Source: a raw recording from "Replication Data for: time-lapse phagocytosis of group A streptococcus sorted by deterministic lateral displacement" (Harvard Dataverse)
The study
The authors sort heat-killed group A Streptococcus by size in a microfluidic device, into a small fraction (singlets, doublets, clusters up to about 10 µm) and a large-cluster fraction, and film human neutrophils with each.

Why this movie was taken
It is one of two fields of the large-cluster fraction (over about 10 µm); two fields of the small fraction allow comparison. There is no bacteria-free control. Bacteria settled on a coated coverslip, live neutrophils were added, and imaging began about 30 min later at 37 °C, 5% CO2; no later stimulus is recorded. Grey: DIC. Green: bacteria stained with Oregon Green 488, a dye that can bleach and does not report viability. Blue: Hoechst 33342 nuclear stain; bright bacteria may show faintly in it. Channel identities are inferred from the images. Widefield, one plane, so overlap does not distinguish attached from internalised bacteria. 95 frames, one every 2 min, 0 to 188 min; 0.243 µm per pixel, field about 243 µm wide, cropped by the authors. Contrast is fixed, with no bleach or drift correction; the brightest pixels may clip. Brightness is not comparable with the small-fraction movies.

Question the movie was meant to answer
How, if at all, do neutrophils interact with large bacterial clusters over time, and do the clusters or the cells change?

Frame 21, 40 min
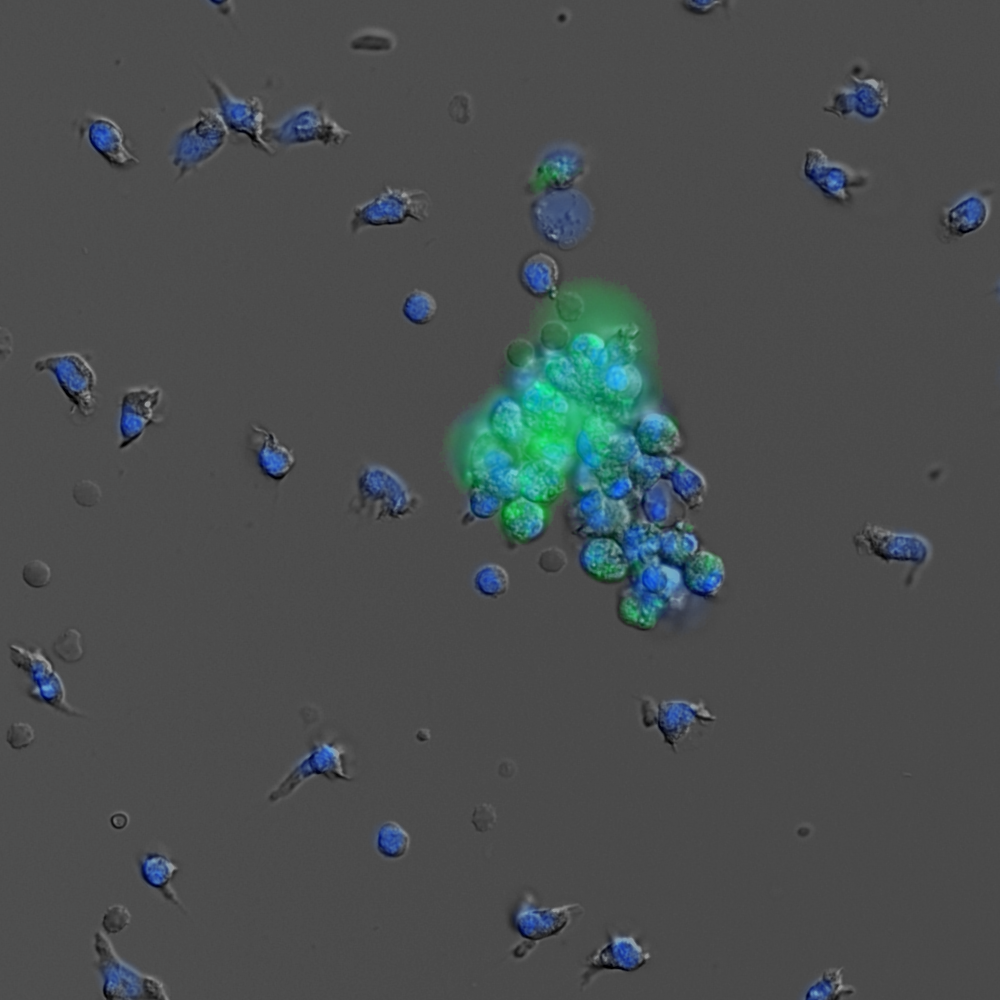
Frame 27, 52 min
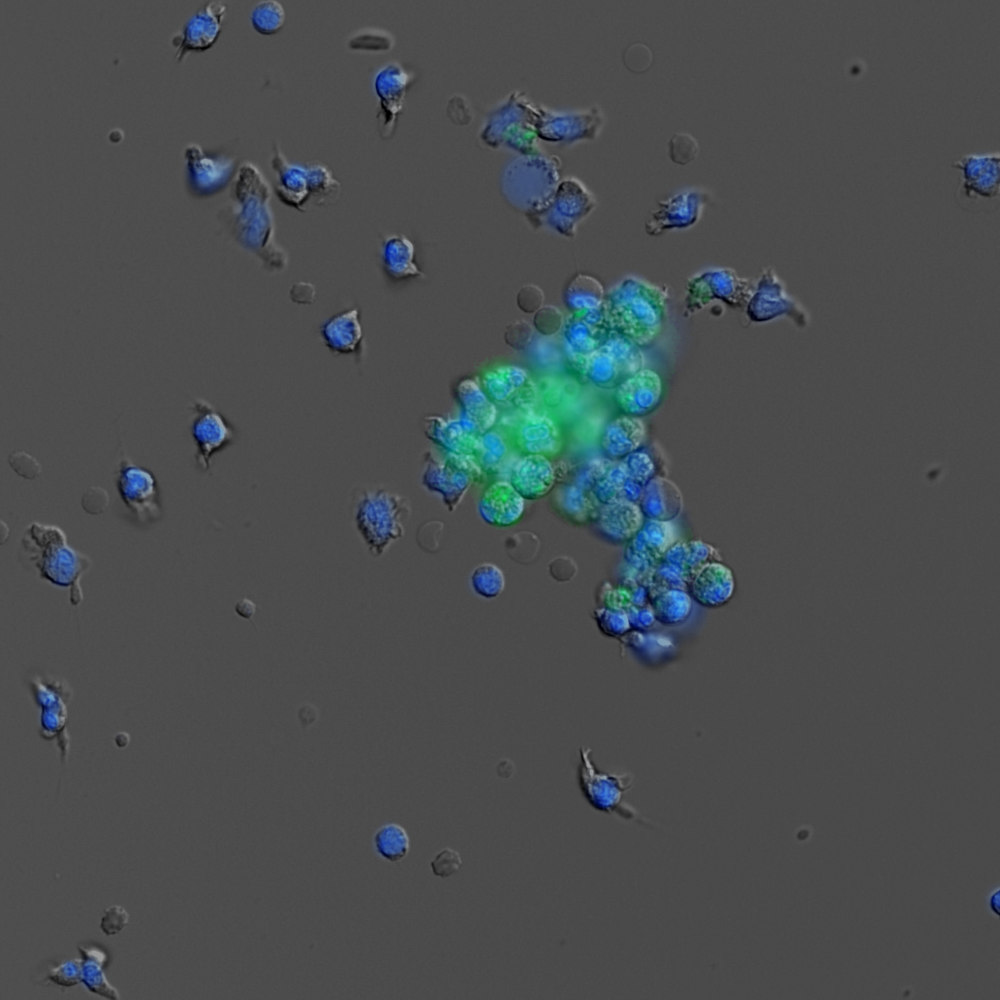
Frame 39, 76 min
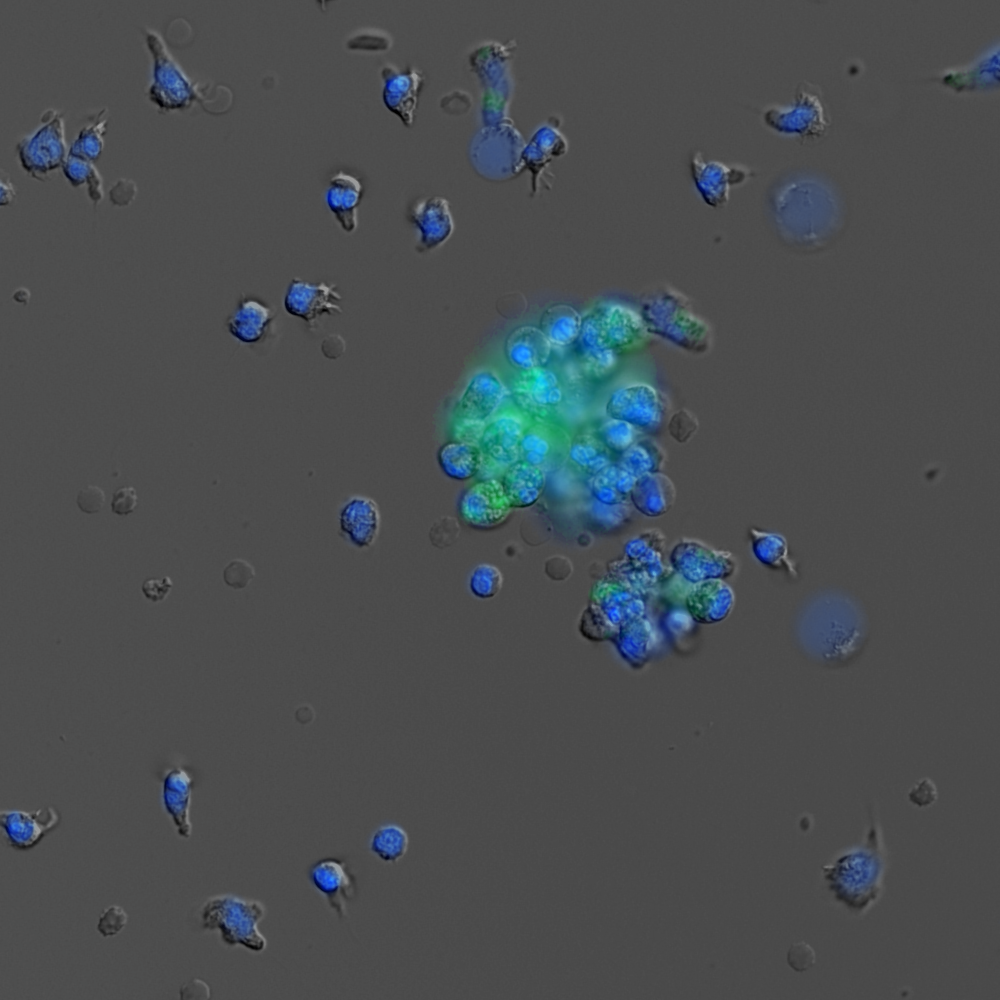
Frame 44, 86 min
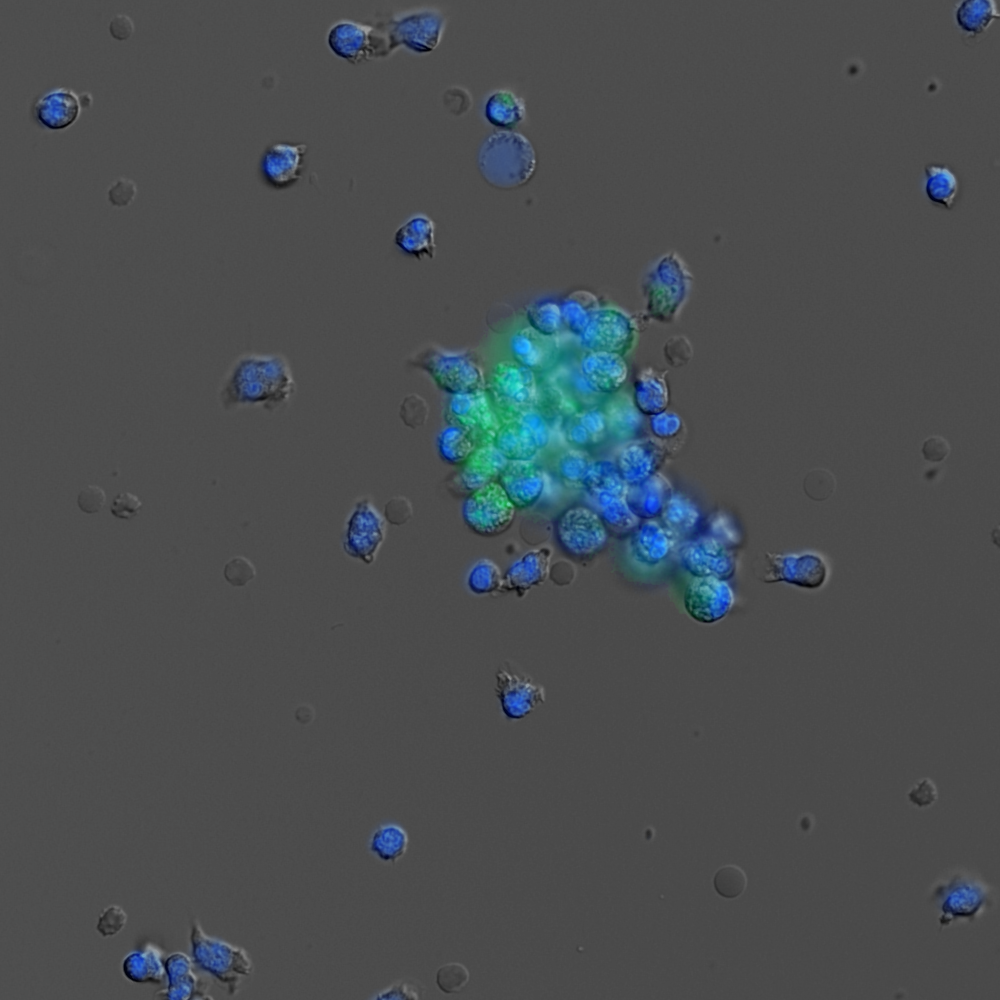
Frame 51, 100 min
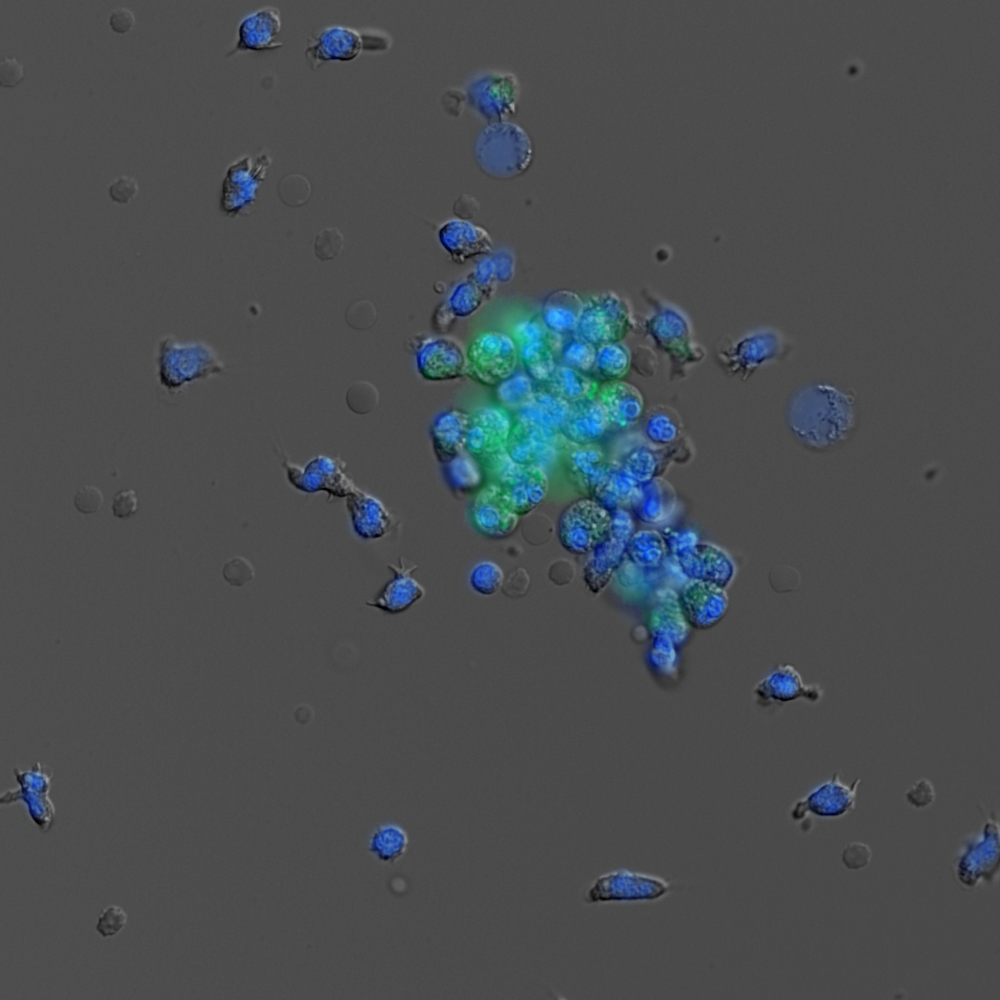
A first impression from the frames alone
A bacteria-carrying neutrophil holds a drifting dead cell for about 150 min, and the pair creeps away from the cluster. Frames: a swollen cell with diffuse Hoechst drifts in fast at 36 min, stops beside the first carrier by 40 min, and stays in or near contact with it until 188 min. Compared across the contact sheets, the swollen disc shifts slowly outward by roughly 25-30 µm (my estimate), and the carrier goes with it. The dark debris near the top edge and the smooth round cell beside the cluster stay put, so stage drift does not explain the shift. The notes record contact and lack of engulfment, but not this joint movement. Inference: the carrier snagged a floating corpse by an adhesive link (chromatin, phosphatidylserine receptors or surface-bound bacteria) and slowly tows or nudges it. The corpse is at least as large as the neutrophil, so failed engulfment followed by towing is plausible. It may also explain why this carrier stopped travelling at about 40 min. Flow acting on a loosely stuck disc is the main alternative.

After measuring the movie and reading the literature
Neutrophil repeatedly shifts a swollen, probably dead cell
In one pair, a neutrophil carrying bacterial label stayed beside a swollen, apparently dead cell for most of two and a half hours while that cell shifted about 28 µm; a bulge between them was visibly stretched once, but whether the neutrophil pulled the cell, pushed it or was helped by passing neutrophils is not settled.

The tests that weaken the finding come first. The carrier did not hold the swollen cell for the whole period: at 56-64 min it withdrew, and the swollen cell moved about 8 µm the other way while other neutrophils touched it. The two do not move together within intervals. A directional test for pulling is positive on all steps (p = 0.018, n = 59), but not when overlapped steps are removed (p = 0.145, n = 34). Steps are largest when the carrier lies over the swollen cell and smallest when it is far away, as pushing would give.

What is seen, in one pair, is still notable. A swollen cell with diffuse nuclear stain floats in and comes to rest beside a neutrophil carrying bacterial label at 40 min. After recapture at 66 min they stay close to the end, about two hours. The swollen cell keeps its size, is not engulfed, and ends about 28 µm from its farthest-back position once drift is removed. Four of four resting objects elsewhere in the field shift 0.5-1.4 µm net, so neither stage drift nor a general creep explains this. The shift is uneven: 12.5 µm on recapture, when another neutrophil also touches it at one frame, then 10 µm over 94 min, then 8 µm at the end.

One event argues for a mechanical link. At 110-112 min a bulge facing the carrier is drawn from about 2 to 4-5 µm as the carrier backs off (by eye). That is 2 frames of 12 in which the two are far apart, and the swollen cell did not follow.

In the other large-cluster movie an unlabelled neutrophil briefly touches a similar cell, leaves with a visible thread, and the cell settles back 2.4 µm and then stays put. That is one brief related case in three movies opened, with no prolonged hold; the small-fraction movies showed no such cell to test. Bacterial cargo is therefore not needed for a thread.

I conclude that contact with neutrophils, mainly the carrier, moved a weakly held dead cell, by pushing and perhaps some pulling (about 60%). Death, link and failed engulfment are inferences; overlap in one plane does not show adhesion. Whether the corpse kept the carrier from travelling cannot be told.

The nearest paper opened, PMC5826238, describes tethering before neutrophils engulf dead cells, and PMC1716176 engulfment of neutrophil remnants. What remains new is one example of prolonged, un-engulfed contact with displacement. The source paper could not be read.

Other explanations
1. Jostling by any neutrophil, carrier included, without a lasting link (about 30%). For: frames 29-34, bigger steps at overlap, weak pull test. Against: the stretched bleb, 1 event.
2. Flow on a loose disc as main cause (about 7%). For: it arrived by flow in the same up-left direction as its later shift. Against: 4 of 4 resting objects hardly move; steps of 0.5, 0, 0.5 µm at 43-46; backward movement at 29-33. Those objects may be better stuck than the disc.
3. Stage drift or tracking as main cause (under 3%): drift is about 1 µm; tracking error is about 0.5 µm, about 1.2 µm when overlapped, against a 28 µm shift.
4. Carrier stopped travelling because of the corpse: cannot tell (about 25%, a separate question). It left the disc at 29-33 yet stayed local, and another label-carrier near the cluster also stays local.

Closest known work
Nearest opened: PMC5826238 (passages), a review: neutrophils avidly phagocytose apoptotic cells, cargo is tethered before internalisation ('tether and tickle'), and particle size affects outcome. Left as new: one live example of long, un-engulfed contact in which the corpse is displaced.
PMC1716176 (opened, passages): neutrophils engulf apoptotic or necrotic neutrophil remnants in inflamed mouse lung. Differs: engulfment in tissue, no displacement.
PMC6746390 (opened, passages): drawn-out tethers during conidial shuttling from neutrophil to macrophage. Differs: both cells alive, cargo transfer.
PMC8230032 (search abstract only): neutrophil membrane tethers under flow. Differs: tether on the neutrophil, no corpse.
PMC12345268 (search abstract only): neutrophils take membrane fragments from a parasite. Differs: live target, killing.

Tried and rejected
First disc tracker failed under overlap; replaced by a rim fit with hand seeds for 18 frames and 5 positions set by eye, checked on overlays. First pull test (1.0 µm/step) was biased because disc position entered both terms; corrected in a check, then stress-tested in a check, where it weakened. Detrended position correlations at nine lags were mixed (-0.29 to 0.35) and are not used. First attempt to track resting cells used wrong coordinates and failed; repeated correctly in a check. Automatic bleb profile unreadable; bleb lengths are by eye. A second swollen cell overlapping the carrier at frame 53 is gone at 54, so capture is not automatic.
Could processing produce it? No averaging or projection was used; smoothing (1 px) and fixed contrast cannot shift a cell 28 µm. But one plane and overlay can mimic contact, so adhesion is not shown by overlap, and green at the junction may lie above or below it. 2 min sampling hides fast pulls. The authors' crop hides where the disc came from.
Still needed and not possible here: annexin V, impermeant DNA dye, DNase, z-stacks, faster frames, and more discs with and without contact.

